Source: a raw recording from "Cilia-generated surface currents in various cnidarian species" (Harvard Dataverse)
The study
The authors filmed live cnidarians of many groups (including corals, anemones, corallimorpharians, octocorals, hydrozoans and jellyfish) with fluorescent beads to trace any water movement along the body surface. There are usually three specimens or colonies per species, with no recorded treatments or controls.

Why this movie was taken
It is one recording of this survey, not chosen for what it shows. The animal is a corallimorpharian, a skeleton-free polyp with knob-tipped tentacles around an oral disc; its orientation is not recorded. A concentrated suspension of 63-75 µm beads was applied at an unrecorded time. Beads are bright dots, clumps or clouds, and discs when out of focus. Cilia are not labelled and no tissue stain is recorded; tints depend on the red fluorescence lighting. Single magnified colour view; the round black border is the edge of the optics. About 14 µm/pixel (inferred); 300 frames, 0.1668 s apart, covering 17.0-66.9 s of a 301 s video (one frame in 5 kept, margins cropped). Beads can also move by sinking, leftover flow or the animal's own movements, and can stick in mucus; whole-view shifts and focus or brightness changes can come from the camera or operator.

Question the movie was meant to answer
Do beads move along the animal's surface, and if so where, in which direction and how fast?

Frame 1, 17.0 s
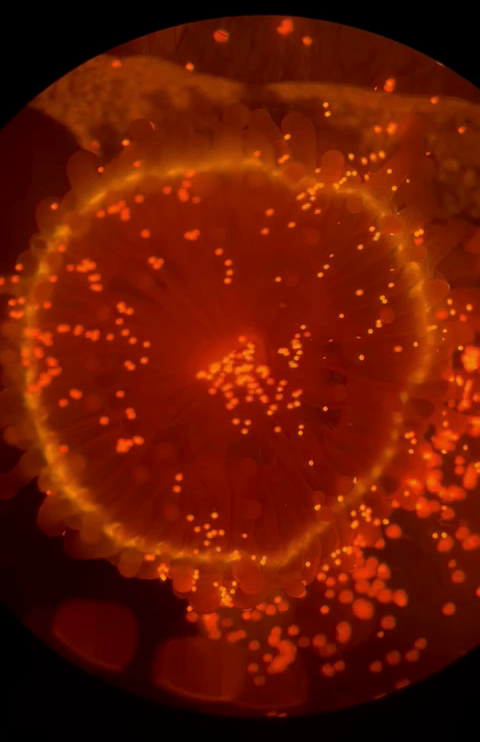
The animal is a corallimorpharian polyp seen face-on, its oral disc fully expanded to about 5.7 mm across. The mouth probably lies at the pale central rise, and the fine radial lines are probably the insertions of the mesenteries that partition the gut below. Short, knob-tipped tentacles crowd the margin; in this group the knobs (acrospheres) carry dense stinging cells. A brighter band circles the disc near the tentacle bases. With no stain recorded it is probably the tissue's own light, since this species makes several fluorescent proteins (PMC8445986), though its source is not shown here.

In many anthozoans, ciliated epidermis and mucus carry particles across the disc, toward the mouth in feeding or off the margin in cleaning. The beads test whether this polyp drives such transport, and which way. They are inert, so they offer weight and touch but probably little of the chemical cue that prey would give.

At present the polyp is relaxed, with neither disc nor tentacles withdrawn from the beads. Beads are clustered around the centre, scattered over the disc and lodged among the tentacles; many blurred ones outside the margin lie at another depth, probably on the substrate. The central cluster could reflect inward transport, but also where beads landed or stuck in mucus, and one frame cannot separate these.

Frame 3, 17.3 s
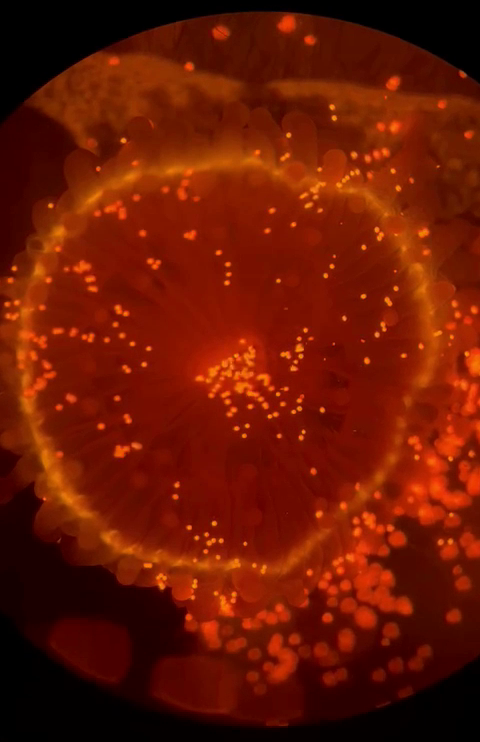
The polyp stays at rest over this third of a second: its disc remains open, no tentacle bends inward and the mouth region does not visibly open or close. The disc margin and the beads do spread slightly outward, but the substrate and the loose beads beyond the tentacles spread in proportion, so this is refocusing rather than the polyp swelling or cilia sweeping beads off the disc.

Beads on the disc keep their arrangement, including the central cluster and the short radial row above it, so no ciliary transport is detectable yet. Slow carriage of tens of micrometres per second would shift a bead by only about a pixel in this time, so it remains possible. Beads held in mucus or resting by their own weight would look the same.

As the central beads sharpen, those outside the margin blur further, which supports the earlier reading that they lie at another depth, probably on the substrate below the disc.

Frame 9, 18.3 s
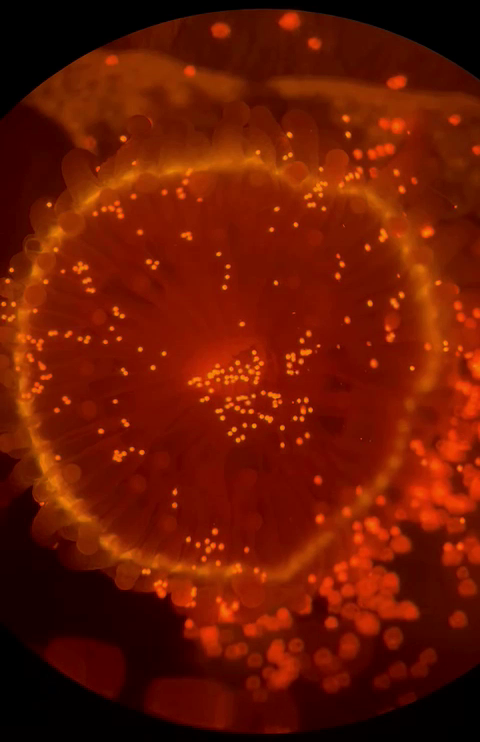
Beads are now moving relative to one another on the polyp's disc, the first sign of local transport. Over one second the central cluster loosens, leaving a bead-free gap between two groups. Within about 1.2 mm of the centre, some beads move up to 0.2 mm outward and others up to about 0.15 mm inward, while most beads midway across the disc and farther out stay within about 0.05 mm of where refocusing alone would put them. Refocusing still enlarges the view by nearly 2%, but it cannot produce opposite directions among neighbours.

Ciliary currents or sliding mucus at tenths of a millimetre per second could do this, and the mixed directions argue against a single sweep toward the mouth or the margin. Another possibility is that muscles around the mouth are stretching the surface and pulling the cluster apart, though I see no clear mouth opening. Residual water flow also remains possible for beads not touching tissue.

The margin and tentacles stay expanded without any feeding or withdrawal response, so any transport is proceeding without a whole-body movement.

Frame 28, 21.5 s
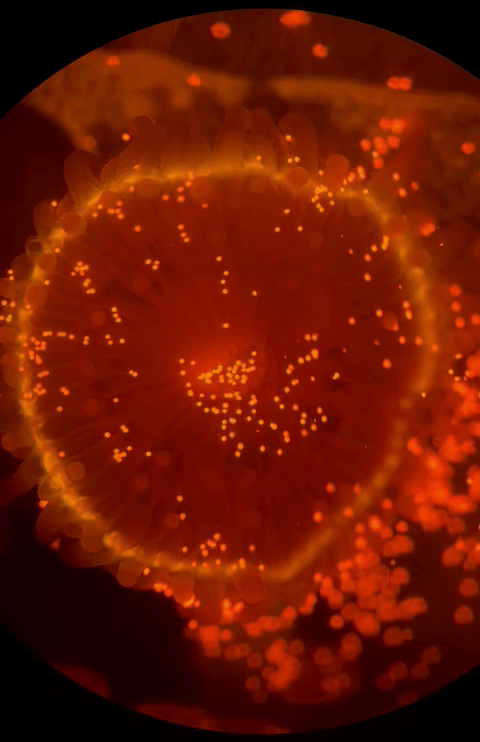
The polyp's surface transport now has a pattern, but beads are not all being gathered at the mouth. On the side away from the dense bead bed, at least two beads travel roughly 0.4-0.6 mm inward toward the central rise. On the side facing the bed, the lower part of the cluster fans outward, and a separate bead near the margin moves about 0.5 mm out to the bright band. Speeds are about 0.1-0.2 mm/s.

Most beads on the central rise stay packed, as do many near the tentacles, perhaps held by mucus or in slow near-surface water. A ciliary stream crossing the disc could explain inflow on one side and outflow on the other, but so could residual flow, since a few loose beads outside the polyp also drift. One disc bead moving against this trend rules out a simple uniform flow at every depth.

The disc outline and tentacles hold nearly still. The packed beads on the rise lie along a crease with lobed edges, probably the lips of the mouth, and this packed band does not widen, which weakens the muscle-stretch explanation.

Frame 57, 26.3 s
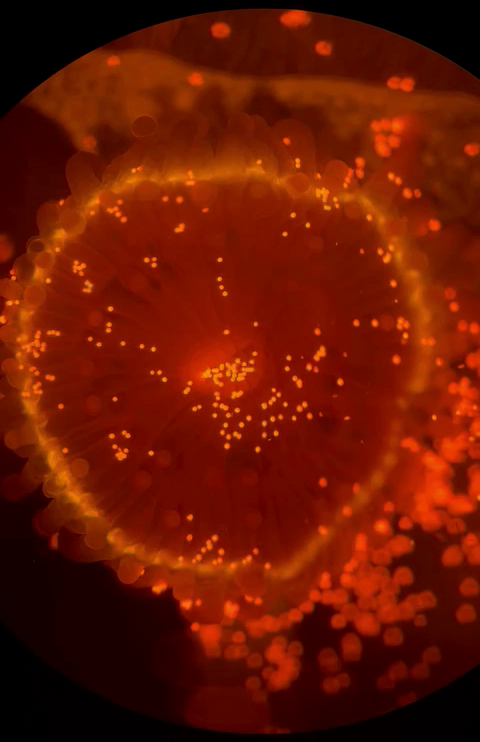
The polyp's surface transport now looks more convergent: beads approach the central rise from several sides, at about 0.1 mm/s. A loose file on the side away from the bed advances roughly 0.2-0.45 mm inward, and beads beside the rise join its packed group. A single bead from another sector also comes in about 0.4 mm.

On the bed-facing side, the fan is circulating rather than simply spreading. Some of its outer beads draw back about 0.3-0.4 mm while inner ones move out by a similar amount, and one bead runs about 0.35 mm mouthward, turns, and heads back out along a different path at about 0.1 mm/s. This weakens my earlier idea of a stream crossing the disc. A uniform residual current can neither bring beads in from opposite sides nor turn one back beside its neighbours. Cilia that move water or mucus mouthward and set up a local eddy are more likely; in a stony coral, vortices 0.2-0.5 mm wide near the surface vanish when the cilia are arrested (PMC7200650). Uneven background flow remains possible.

Transport is still patchy. Many beads barely move, probably held in mucus, while some near the margin drift outward, by up to 0.3 mm. With the disc open and no bead seen to pass inside, arrival at the rise is not yet feeding.

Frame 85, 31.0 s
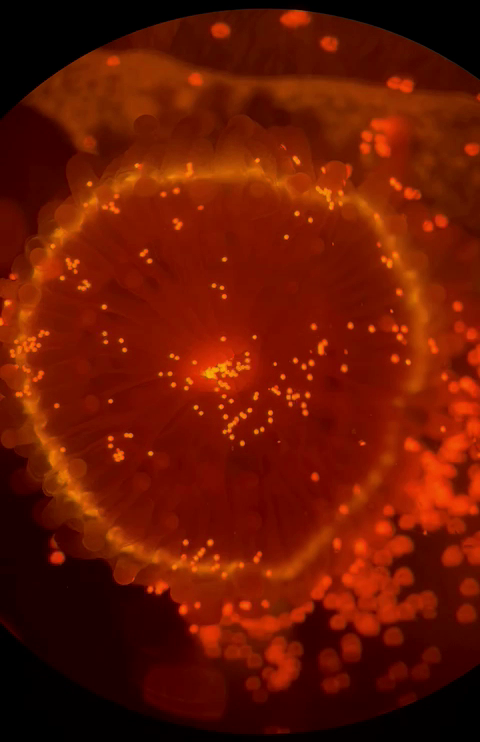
The polyp's surface transport now separates into two zones: beads near the mouth region keep converging, while several outer ones creep toward the margin. On the side away from the bead bed, the file nearest the central rise advances about 0.2-0.65 mm, and beads on the rise crowd and overlap along the crease at its crest. In the bed-facing fan, outer beads draw in about 0.4 mm while others nearer the rise move out 0.2-0.4 mm, so the local circulation continues. By contrast, one bead near the margin moves steadily outward about 0.4 mm (0.09 mm/s) into the bright band, and several outer groups shift outward by about 0.1 mm while the band holds nearly still.

Opposed ciliary or mucus flows, mouthward inside and cleaning outside, could explain this. Beads sliding down a gently contoured disc, or a recirculating flow, could too. The outward drift noted earlier now looks more like a regional pattern.

Beyond the tentacles, a bead clump moves away by about 0.3 mm, trailing a faint link that may be mucus. The disc stays open, with no swallowing yet distinguishable from beads piling up.

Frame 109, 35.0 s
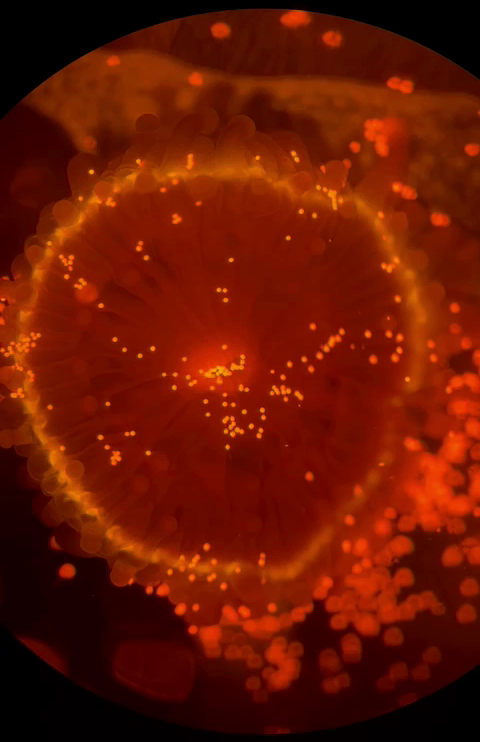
The polyp's near-mouth transport stays organised into narrow files, but these do not all run mouthward. The loose file on one side advances another 0.15-0.45 mm toward the central rise. Scattered beads on the opposite side draw into a narrow radial file, yet most of them move 0.1-0.4 mm marginward as they line up. The bed-facing fan contracts into two groups, and some of its beads still turn back on looped paths about 0.5 mm long. Ciliated tracts or mucus strands probably gather the files; shallow grooves over the mesentery insertions could also do so. Beads on the rise now form a tighter, elongated row along the crease, which fits a slit-like mouth, though no bead can yet be seen going in.

Many outer beads still creep about 0.1 mm marginward while the substrate holds still. A strongly blurred bead, probably in the water above, instead passes inward over that outer zone, about 0.6 mm at 0.15 mm/s. Outward surface flow beneath returning water fits this and strengthens recirculation as an explanation, but residual current could also carry that bead. The disc and tentacles remain relaxed.

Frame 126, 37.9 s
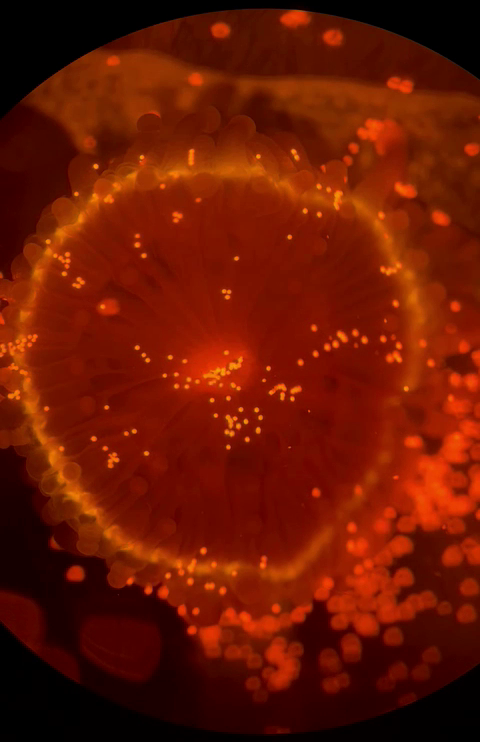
The polyp's inward transport is uneven along its surface. On the side away from the bead bed, the loose file still advances about 0.25-0.3 mm toward the mouth region (0.1 mm/s), but beads already beside the central rise barely move, so arrivals are closing up behind them. Mucus could be holding them there, or near-surface flow may slow at the rise. The opposite file keeps moving the other way, 0.1-0.25 mm toward the margin, and flattens and spreads lengthwise as it goes.

Outside this zone, one bead moves steadily marginward by about 0.2 mm, and several others creep out 0.05-0.15 mm. The blurred bead continues inward about 0.3 mm, now passing over a sharp bead that hardly moves. This strengthens the case for different motion at different depths, and fits water returning above an outward-moving surface. However, large defocused objects beyond the tentacles drift the opposite way from a nearby loose bead, so residual flow remains a serious alternative. The disc stays expanded. Beads along the mouth crease look fewer than three seconds earlier, but overlap still hides how many are there.

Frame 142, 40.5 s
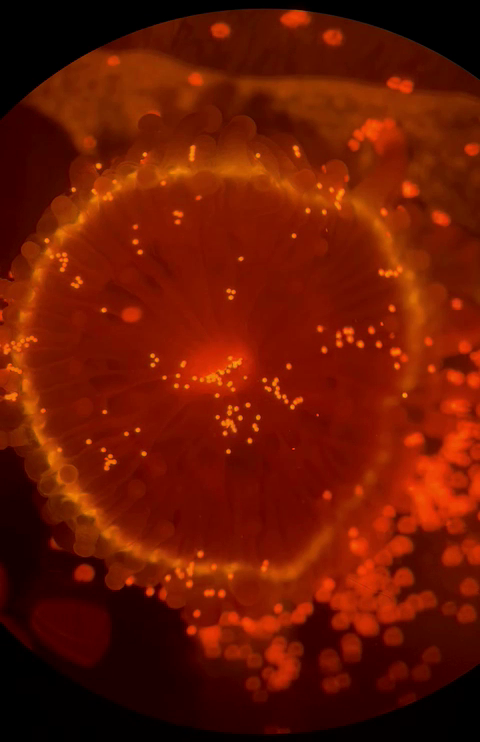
The polyp's surface flows oppose each other within a fraction of a millimetre. On the bed-facing side of the central rise, one bead 0.7 mm out moves about 0.3 mm toward the margin while a neighbour 1.0 mm out moves 0.3 mm mouthward, so they trade places. This looks like circulation within the group rather than a line where inflow and outflow part. The larger divide still holds in most sectors: beyond very roughly 1.2-1.4 mm, many beads creep away, while the trio on the opposite side travels about 0.2 mm inward from a similar distance.

Residual current alone would hardly reverse across so short a line. Small ciliary eddies, or sheared mucus, could do it. The blurred bead continues inward at about 0.14 mm/s, leaving the sharp bead beneath it in place, which again fits depth-dependent flow. However, large defocused objects drift away outside the polyp, so background flow persists.

On the rise, the bead at one end of the row dims to a speck against the edge of the crease while its neighbours stay sharp. That is the first sign that the slit is a mouth taking beads in. Disc and tentacles stay relaxed.

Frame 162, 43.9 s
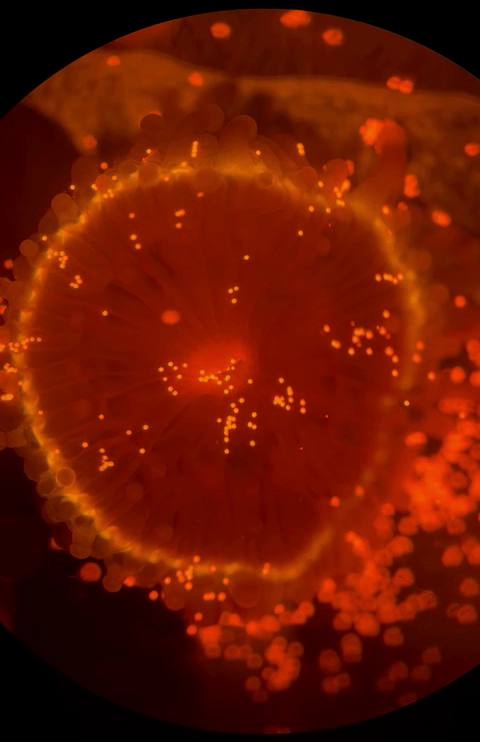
The polyp is now taking beads in at a slit-like mouth on the central rise. Beads lined up against a sharp lip edge are cut to crescents, then specks, and vanish within a second or two, while beads just beside them stay sharp. Defocus would have blurred the neighbours too. About a dozen beads remain on the rise, against nearly twenty six seconds ago, although beads arrived and none was seen to leave. Whether cilia or closing lips draw them in is not visible.

The disc keeps its two-zone transport. On the bed-facing side, the looser group draws into a narrow radial column, its inner beads edging mouthward while its outermost stays put. The neighbouring file instead bunches and shifts slightly outward, as local eddies or shifting mucus could make it do. Across much of the outer disc, beads move about 0.1-0.2 mm marginward, up to 0.06 mm/s, while the band barely shifts; beside the bed, some of the outermost edge 0.1-0.15 mm inward instead.

The blurred bead travels another 0.55 mm (0.16 mm/s), still closing on the mouth region, while a large defocused object outside leaves in roughly the opposite direction. Returning water remains plausible, but their depths are unknown.

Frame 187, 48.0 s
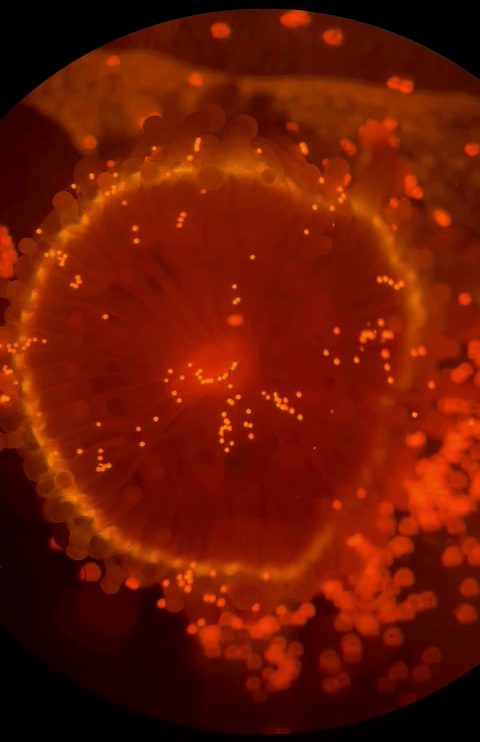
The polyp keeps taking beads in at its mouth. On the rise, a few more specks disappear under the lip edge, and new arrivals take their place, so that by the end beads form a continuous curved row along the slit. Refilling by fresh beads, not the return of hidden ones, repopulates its inner end.

The two-zone surface transport persists, and the divide now shows clearly on the side away from the bead bed. Three beads up to about 1.9 mm from the mouth region move 0.1-0.2 mm inward, while two slightly farther out move about 0.1-0.15 mm marginward. Elsewhere on the outer disc, beads creep outward up to 0.06 mm/s as the band holds still. Opposed ciliary or mucus flows still fit.

The blurred bead speeds up to about 0.22 mm/s but passes beside the central rise instead of turning into it. A defocused clump beyond the tentacles enters travelling the same way. This weakens my returning-water explanation and favours a current crossing above the polyp.

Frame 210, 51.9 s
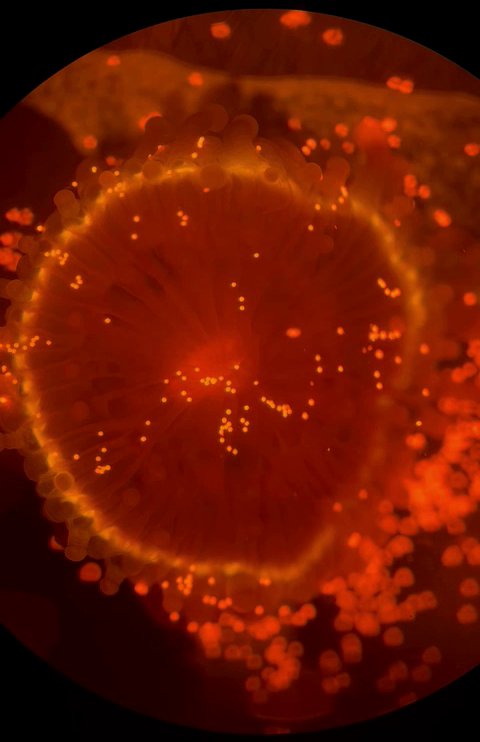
The polyp swallows part of the row along its mouth: three or four beads in the middle of the curved row thin against the lip edge and vanish within about two seconds, leaving the row broken. A single bead still sits at one end of the slit.

On the side away from the bed, beads are still drawn mouthward, more slowly with distance. A bead about 1.1 mm out advances 0.2 mm (0.05 mm/s), one 1.4 mm out 0.15 mm, and those farther out less than 0.1 mm; just beyond, beads edge marginward or sideways. That gradient suits opposed ciliary or mucus flows weakening toward their divide.

The divide is irregular. On the bed-facing side, an inner bead leaves its file mouthward while a neighbour about 1.6 mm out goes 0.15 mm marginward, yet in the adjacent sector a group reaching 2.6 mm moves 0.15-0.35 mm inward.

The blurred bead now heads marginward at 0.21 mm/s, toward that inward-moving group. This supports a current crossing above the polyp, and makes it unlikely to be what carries the surface beads. A large defocused object outside leaves the opposite way, so the water flow is sheared or swirling.

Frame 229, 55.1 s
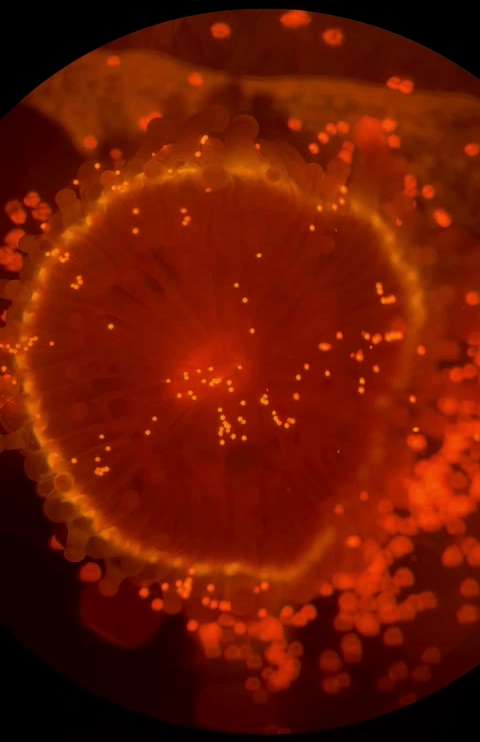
The polyp's inward transport quickens in the sector beside the bead bed. Beads from about 1.3 mm out almost to the bright band move 0.15-0.3 mm inward at 0.05-0.1 mm/s, where they had been creeping at half that or less, while the blurred bead goes marginward past them at 0.15 mm/s. Opposite motion in one sector strengthens the case that the surface layer, probably moved by cilia or mucus, is separate from the current above.

At the mouth, the bead that had waited at the end of the slit is covered from one side by the lip and gone by 53.2 s, beside neighbours that stay sharp. A second bead then moves in from the flank and reaches the same spot at about 54 s.

On the side away from the bed, the innermost bead of a loose group breaks away obliquely mouthward by about 0.3-0.4 mm, speeding up late, while those behind only shift sideways; my smooth speed gradient was too simple. The bed-facing column contracts about 0.1 mm inward, then stalls. Its neighbouring file bends into a curve as an outer bead joins, which suggests local shear or shifting mucus.

Two beads in another outer sector still creep about 0.1 mm marginward, with no tentacle response.

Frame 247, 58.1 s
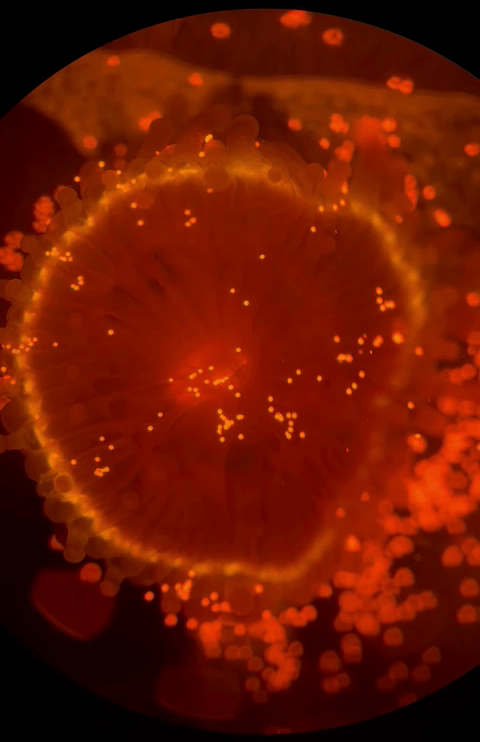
The polyp takes in the bead that had just reached the end of its mouth slit: it dims from about 55.5 s and is gone by 56.5 s, at the same spot where the previous bead vanished, while nearby beads keep their brightness. Repeated uptake at one place marks this as part of the mouth.

Inward transport still reaches close to the bright band in the sector beside the bead bed. Sharp beads there move another 0.15-0.2 mm toward the mouth region at 0.05-0.07 mm/s, slower than before, while a blurred bead nearby drifts about 0.3 mm marginward. That supports a mouthward surface layer beneath a separate current.

On the side away from the bed, the leading bead travels a further 0.3-0.4 mm obliquely to the edge of the central rise, while those behind lag or slip sideways. In another sector the inner pair edges 0.07-0.12 mm inward as beads farther out stay put, perhaps held in mucus. Elsewhere an outer pair creeps 0.1-0.16 mm marginward.

In the curved file, several beads go about 0.25 mm outward while one comes 0.3 mm inward, which suits local circulation or sliding mucus better than a fixed ciliary tract. A large defocused object outside leaves at about 0.3 mm/s, so background flow persists.

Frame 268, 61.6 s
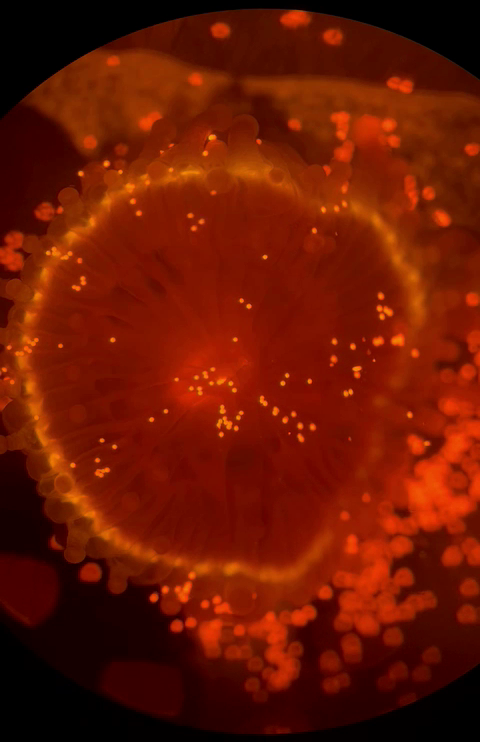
The polyp still draws beads mouthward in several sectors, but delivery to the mouth region looks less reliable. On the side away from the bead bed, the bead that had reached the edge of the central rise backs off about 0.15 mm, slowing as it goes. Behind it, a bead closes about 0.25 mm on its nearly stationary neighbour. In the sector beside the bed, beads continue inward 0.1-0.2 mm.

At the mouth, the short row of beads in the slit shrinks to one diffuse glow while the beads around it stay sharp, as if the last of the row were sinking beneath the lips.

The curved file stretches out again: its inner beads move up to 0.45 mm mouthward while outer beads slip marginward. Alternate bunching and stretching suits a local eddy, or beads sliding on mucus near an unstable divide.

A faint, strongly defocused bead crosses the outer disc at about 0.7 mm/s, over a group that shifts only about 0.1 mm. Large defocused objects on the polyp's opposite side travel the other way at about 0.25 mm/s, so a swirling current probably lies above. Surface beads largely do not follow it, though it may nudge some. Disc and tentacles stay relaxed.

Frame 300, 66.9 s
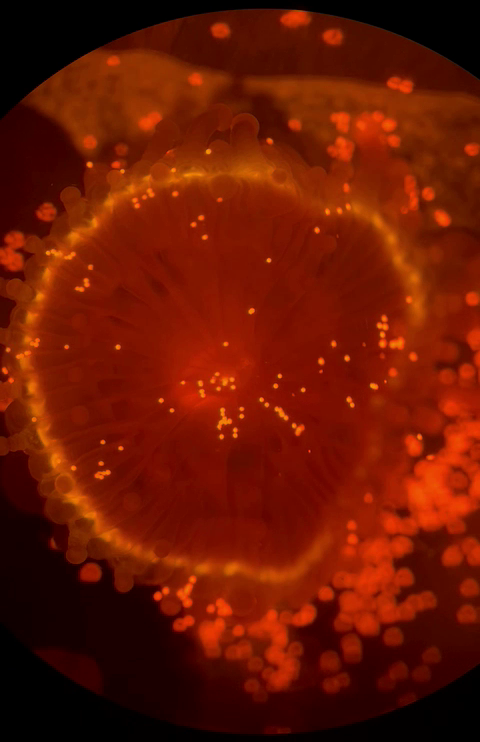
The polyp keeps gathering beads near its mouth region, but its outer beads now suggest that background flow contributes. On the bed-facing side, the loose curved group closes into a compact radial file, its outer beads moving up to 0.25 mm mouthward. Opposite, a trailing bead catches its neighbour, and the bead that had stalled resumes a slow, oblique approach. Another swings about 0.35 mm around its partner and ends closer to the rise.

Farther out, beads on the side away from the bed edge 0.1-0.2 mm inward, while near the bed a pair travels about 0.35 mm marginward beside others still moving inward. These outer shifts share roughly one direction across a stationary disc, matching the fast blurred bead overhead. A weak current may therefore nudge them, so I attributed too much outer creep to cilia. Convergence near the mouth from opposing sides still favours ciliary or mucus transport.

Uptake has nearly stopped. About ten beads remain on the rise, a number that hardly changes in these five seconds, and a diffuse glow persists in the slit, probably from beads lodged beneath the lips.

